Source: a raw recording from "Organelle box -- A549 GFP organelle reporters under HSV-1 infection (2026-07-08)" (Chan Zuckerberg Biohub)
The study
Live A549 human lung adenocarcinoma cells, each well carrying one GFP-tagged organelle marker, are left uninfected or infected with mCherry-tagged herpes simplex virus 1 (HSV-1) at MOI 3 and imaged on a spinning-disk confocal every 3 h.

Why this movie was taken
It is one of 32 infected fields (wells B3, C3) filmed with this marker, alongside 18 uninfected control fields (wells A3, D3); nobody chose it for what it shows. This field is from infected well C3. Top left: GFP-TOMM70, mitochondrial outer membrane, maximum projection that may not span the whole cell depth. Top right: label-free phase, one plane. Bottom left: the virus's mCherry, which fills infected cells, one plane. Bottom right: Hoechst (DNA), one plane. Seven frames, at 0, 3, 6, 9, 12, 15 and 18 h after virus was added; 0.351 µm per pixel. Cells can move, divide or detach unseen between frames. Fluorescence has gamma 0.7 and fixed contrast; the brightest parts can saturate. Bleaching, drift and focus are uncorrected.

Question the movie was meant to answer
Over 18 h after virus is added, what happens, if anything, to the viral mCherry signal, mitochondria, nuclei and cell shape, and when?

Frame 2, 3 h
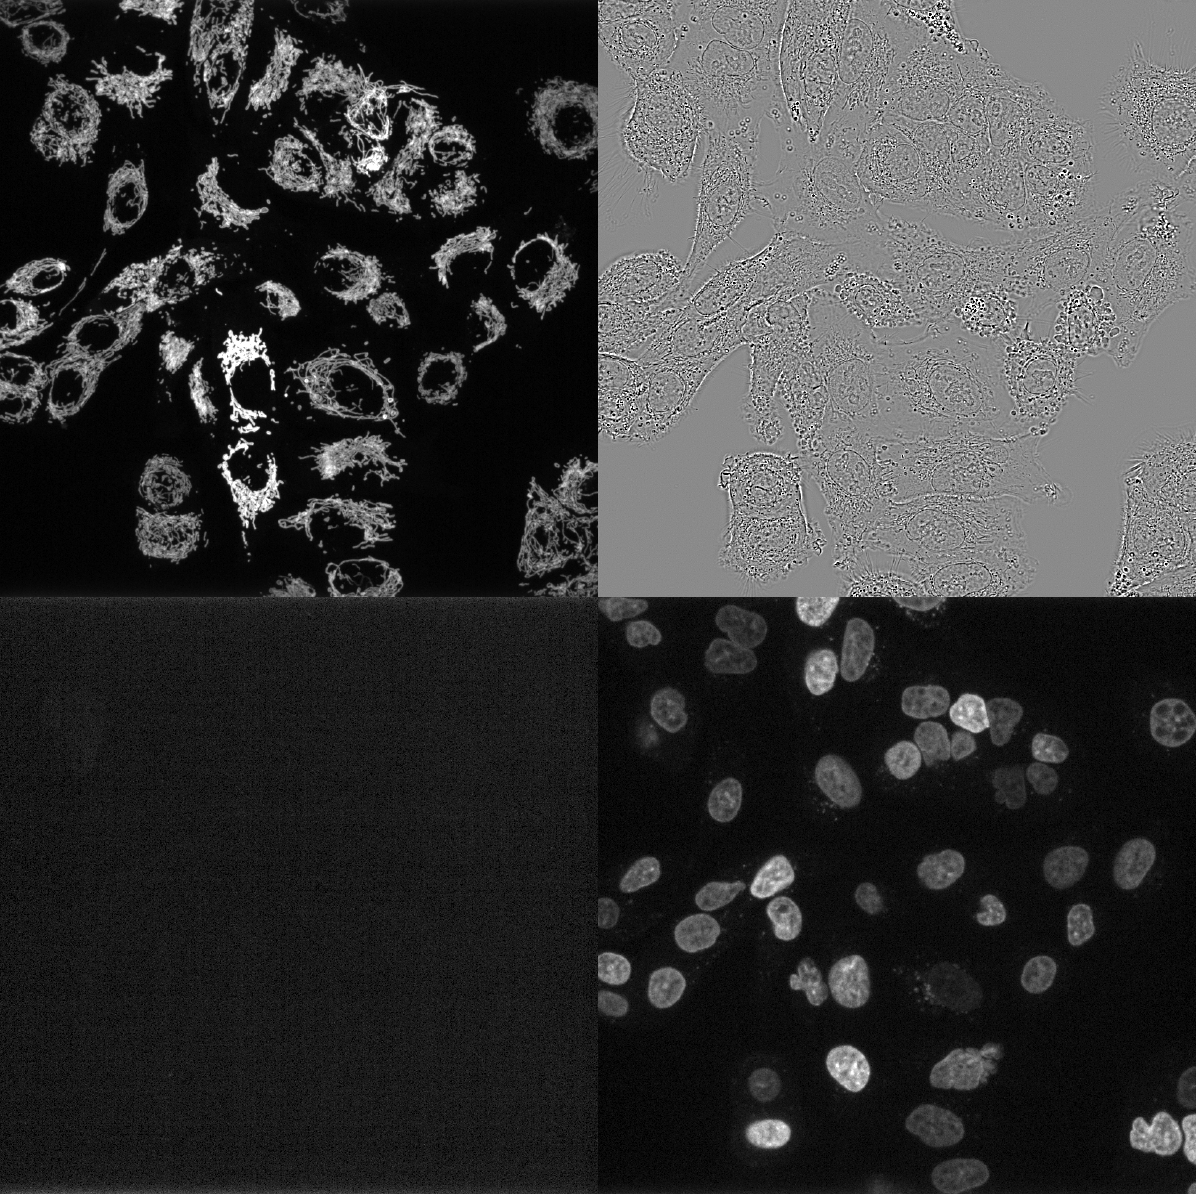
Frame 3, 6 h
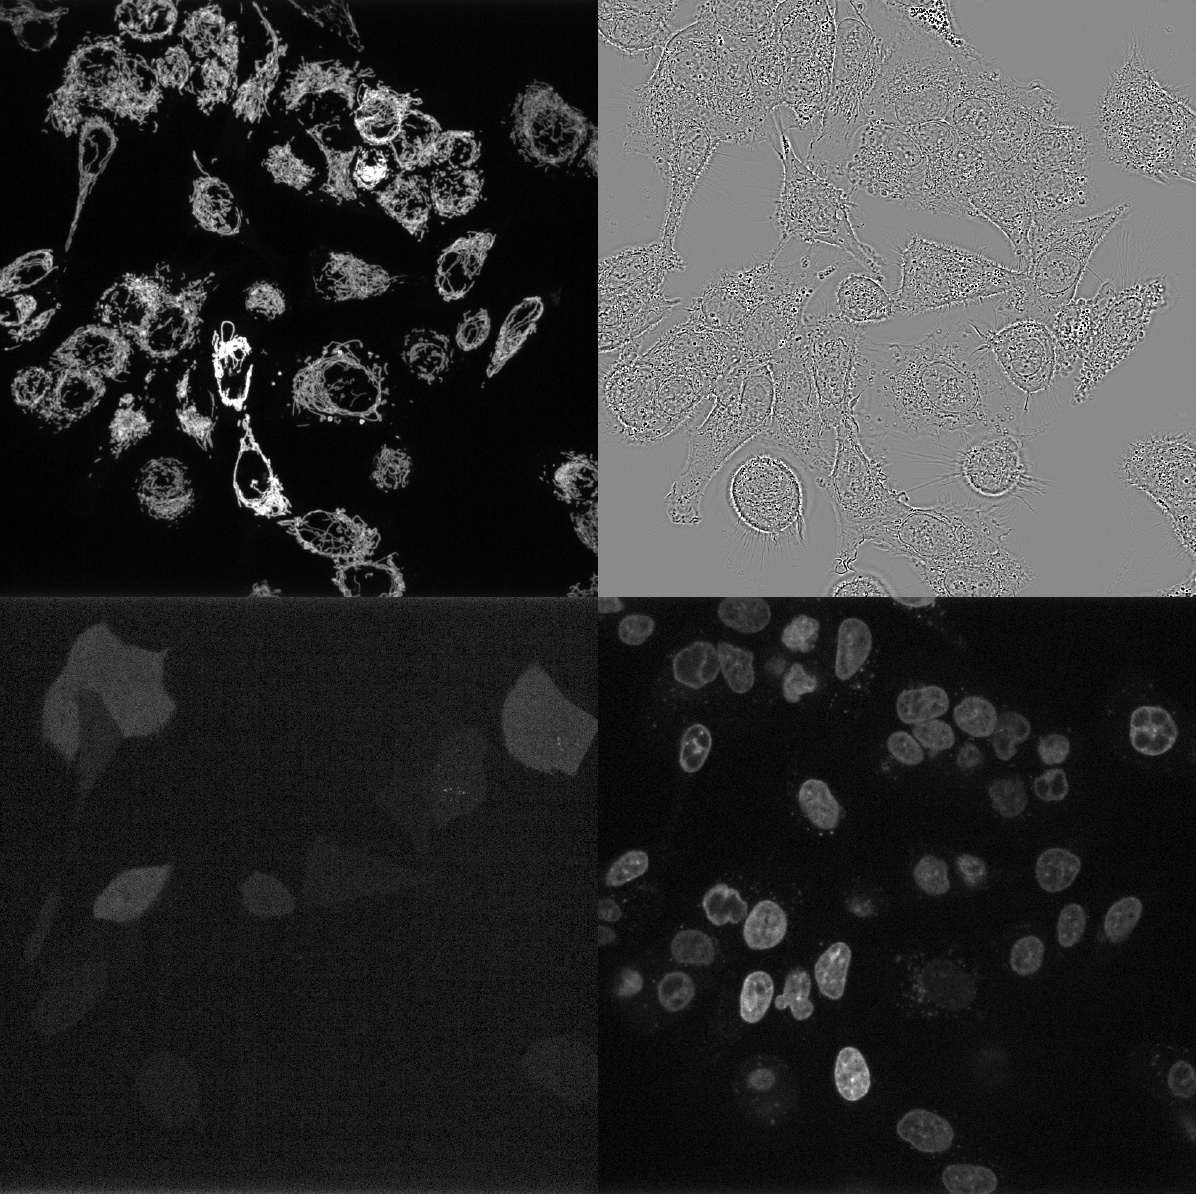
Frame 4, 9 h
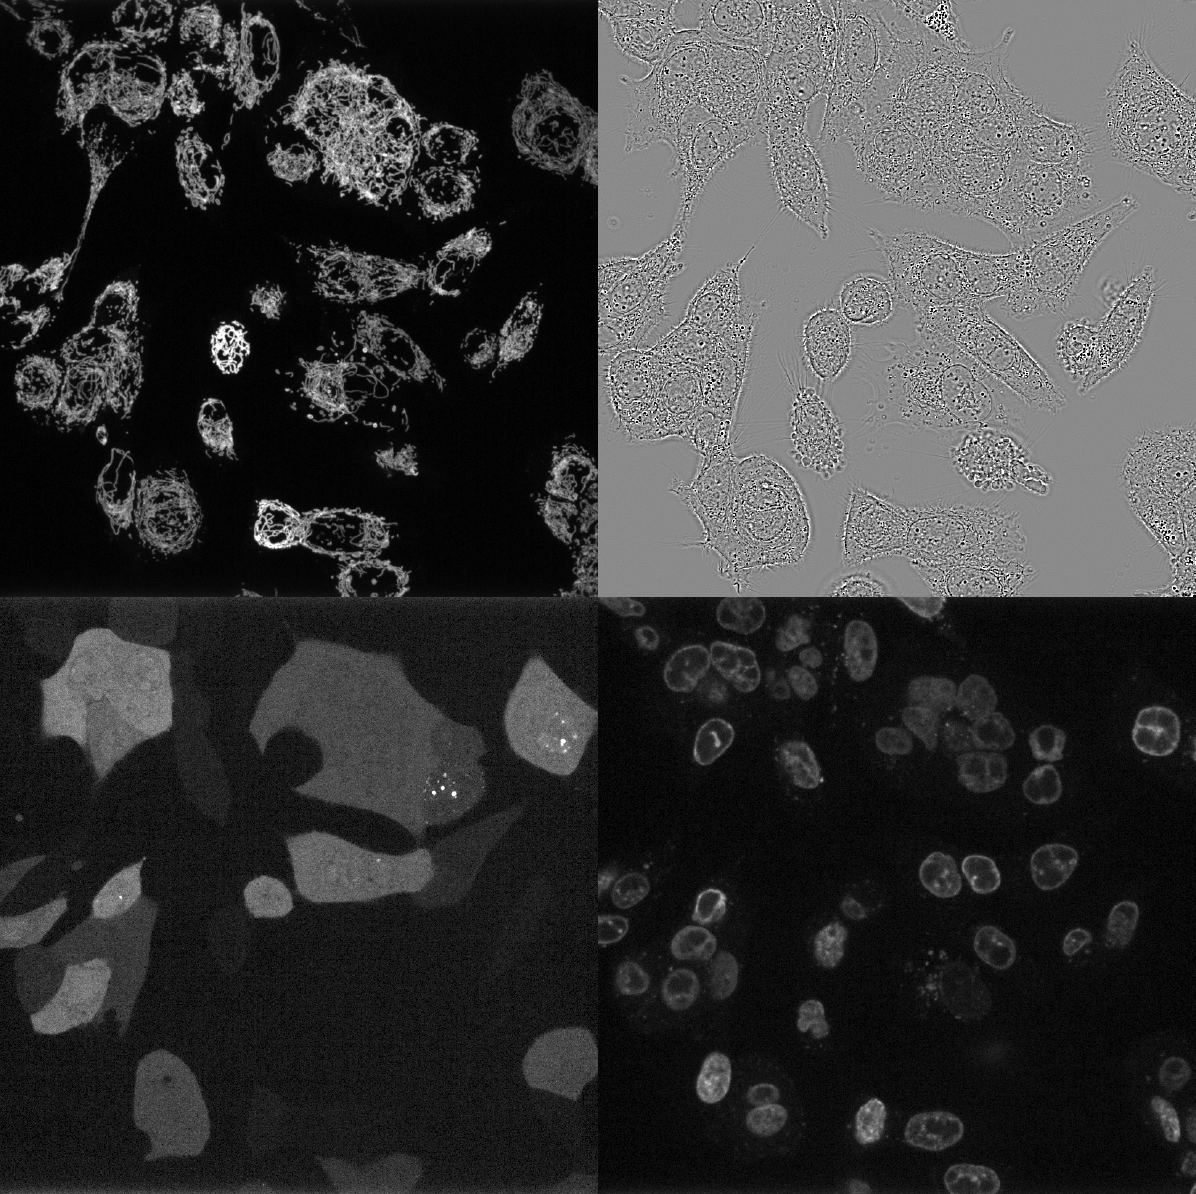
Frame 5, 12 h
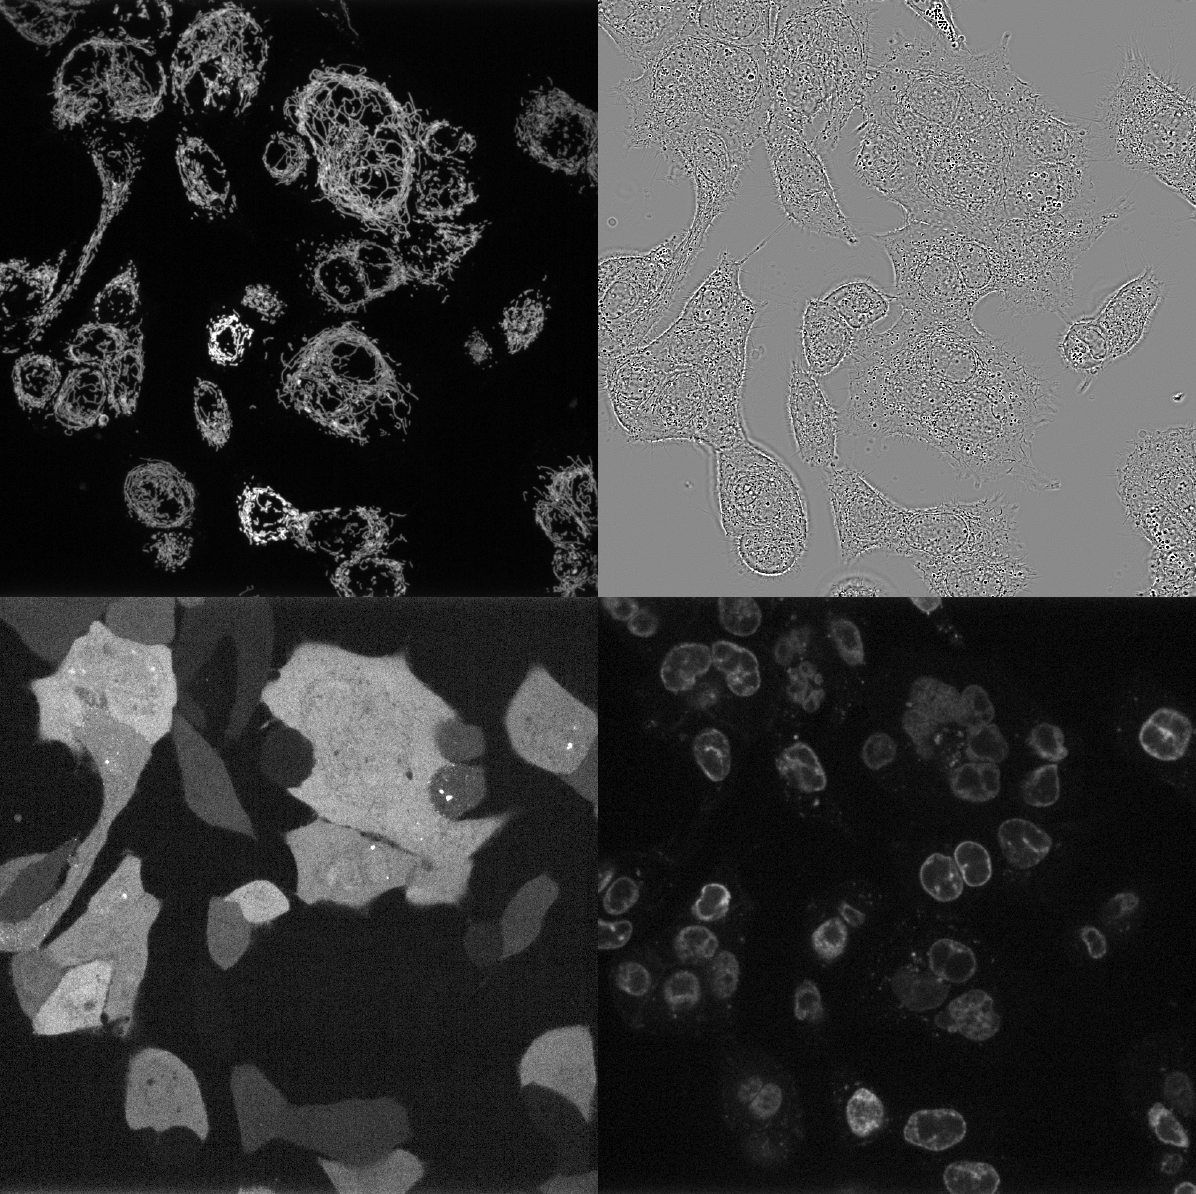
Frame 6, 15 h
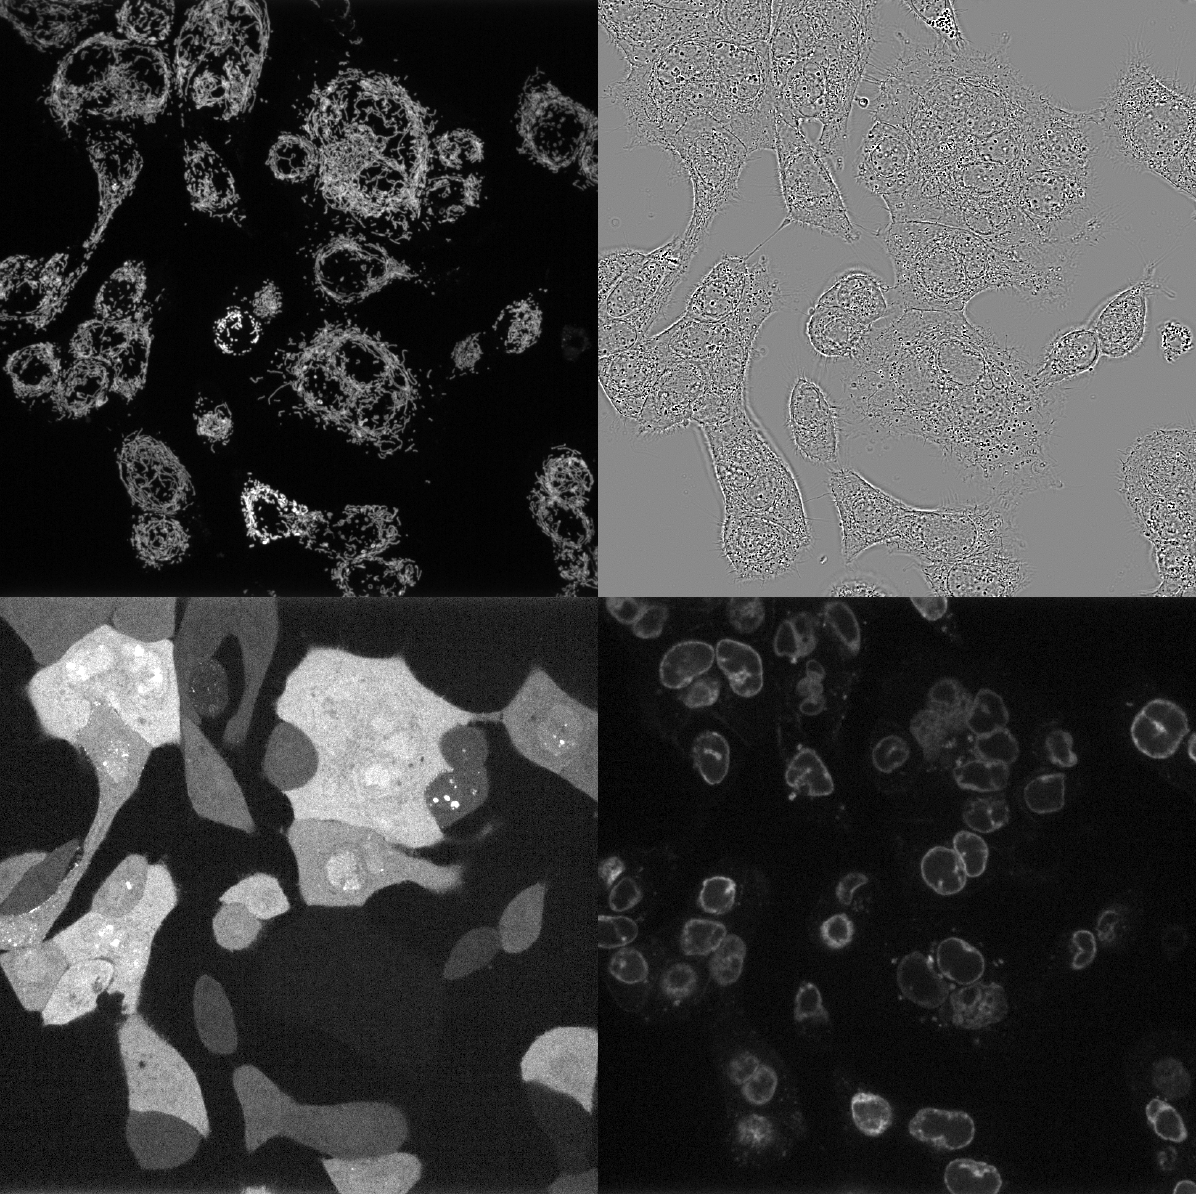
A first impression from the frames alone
A six-nucleus syncytium forms mainly from cells with no detectable viral reporter. Seen: several separate TOMM70 rings at 6 h give way to one network around about six nuclei at 9 h, with one even mCherry level across territory that was mostly at background at 6 h. The already positive cell at the right margin stays outside. Knowledge: HSV-1 can fuse cells through gB, gD and gH/gL at the surface, and syncytial mutations in gB or gK increase fusion. Inference: reporter level is a poor guide to fusion competence. Fusion may use glycoproteins made before mCherry is detectable, glycoproteins delivered by virions, or one strongly competent cell that recruits its neighbours. The 3 h gaps leave the order of joining unknown.

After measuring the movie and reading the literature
Infected cells fuse with neighbours showing no reporter
Between 6 and 9 hours after herpes virus was added, six neighbouring lung cells merged into one, although at 6 hours four of them showed no sign of the virus's red reporter, one was borderline and one glowed faintly.

Tests that would settle the cause cannot be run on these data: blocking glycoproteins or viral expression, sequencing the virus, labelling membranes and imaging faster. In uninfected fields there is no reporter to show mixing. What follows is a description of 4 events found by eye.

Six A549 cells became one syncytium between 6 and 9 h. At 6 h the nuclei sit in separate mitochondrial networks; at 9 h one network encloses them and mCherry is nearly flat across former borders (124-138 at six nuclei), with steps against neighbours. The territory persists to 18 h and gains a seventh nucleus by 12-15 h. At 6 h four of six were at background, one borderline and one weakly positive. Three of three other touching cells examined stayed out: two positive, one dark. The first reader's observation holds, except that its margin cell lay across a gap.

Three more clear events were found. In the main movie's upper left and in another well (B_3_14), a weakly positive cell merged with a dark one. In C_3_13, all parts were near background at 3 h and two measured nuclei were at 29-35 at 6 h. So 3 of 4 events had a positive member in the preceding frame and 1 of 4 did not. B_3_11 was ambiguous.

The best reading is ordinary herpesvirus fusion, with an early-infected cell taking in neighbours that were uninfected or not yet reporting. That reporter level is a poor guide to fusion competence is only partly supported: a dark cell may be a passive partner. The island's 95-fold rise over its clear donor, against 2- to 20-fold elsewhere, suggests several infected members but is not decisive. C_3_13 and an uncertain lower-left merge leave room for fusion before detectable reporter. Resistance of bright cells, which I first entertained, is not supported, since dark cells also stayed out and positive ones fused.

Could the display have produced this? Projection or crowding can mimic a shared ring, as in uninfected cells. Single-plane mCherry can match by chance: lower-left neighbours matched at 12 h yet were separate at 15 h. One plane may miss weak signal elsewhere in a cell, and averaging and gamma limit detection, so 'dark' means below about 2-5 units. These do not explain the joint change in mitochondria, borders and reporter that persists over four frames.

The nearest opened paper, PMC5962101, reports a gB mutant that prefers to fuse with uninfected neighbours; PMC5671993 shows reporter onset varying by more than 3 h. Only the live reporter history of these few events is new.

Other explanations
1. Members fused using glycoprotein made before any detectable reporter (about 20%). For: C_3_13, with no positive member at 3 h, and a possible dark-dark merge in the main lower left (5.0 and 0.5 at 6 h, 87 and 87 at 9 h; tracking uncertain). Against: a positive member in 3 of 4 clear events. The C_3_13 reporter could have switched on before fusion, within the 3 h gap.
2. Fusion from without by incoming virions (below 5%): cells still separate at 3 h; inhibitor test impossible here.
3. Crowding or stacking with matching reporter (below 3% for the island). Matching level alone is not proof: main lower-left neighbours matched at 12 h (346-369) yet were separate at 15 h (449 against 678-714), and two B_3_11 cells near 310 kept a visible border. The island also has merged mitochondria, lost borders and persistence.
4. Pre-existing multinucleate cells (below 2% for the island): separate networks at 6 h. One C_3_13 partner was already paired or binucleate.
5. Positive cells are protected from fusion, e.g. by gD interference: untested. Against a strict rule: n7 and the main upper-left cell were positive and fused.

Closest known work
Nearest: PMC5962101 (opened at passages). HSV-1 with syncytial gB.A855V in Vero cells 'prefers to drive fusion with neighboring uninfected cells'; the paper also says cell fusion rarely occurs in HSV-1 infections. Same: infected cells take in apparently uninfected neighbours. Differs: end-point assays, known mutant, drug treatment; no live reporter history in passages read.
PMC5671993 (opened at passages): mCherry HSV-1 at MOI 5; reporter onset varies by more than 3 h between cells. Same: dark does not mean uninfected. Differs: no fusion in passages read.
PMC13556964 (opened at passages): review; syncytial HSV-1 fuses infected with adjacent uninfected tumour cells.
PMC1779275 (abstract only): fusion from without by strain ANG path.
PMC10892784 (abstract only): hyperfusogenic gB.
Left as new: only a live, per-cell reporter history before fusion in A549 cells, for 4 events.

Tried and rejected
My earlier reading that bright neighbours resist fusion: dropped. Dark touching cells also stay out (main left cell; B_3_14 cell at 2.9 at 6 h, 0.1 at 9 h), and positive cells did fuse.
My earlier statement that C_3_13 has no clear case: wrong; a check shows one.
TOMM70 ring as sole fusion marker: rejected.
Equal mCherry in one frame as sole marker: rejected. The automated pair list (45% of close pairs match within 10%, 6% of far ones) includes non-fused pairs, lobed nuclei and binucleate cells, so it is not a fusion count.
Uncorrected mCherry for calling positives: rejected.
Events were found by eye, so they are not a rate.

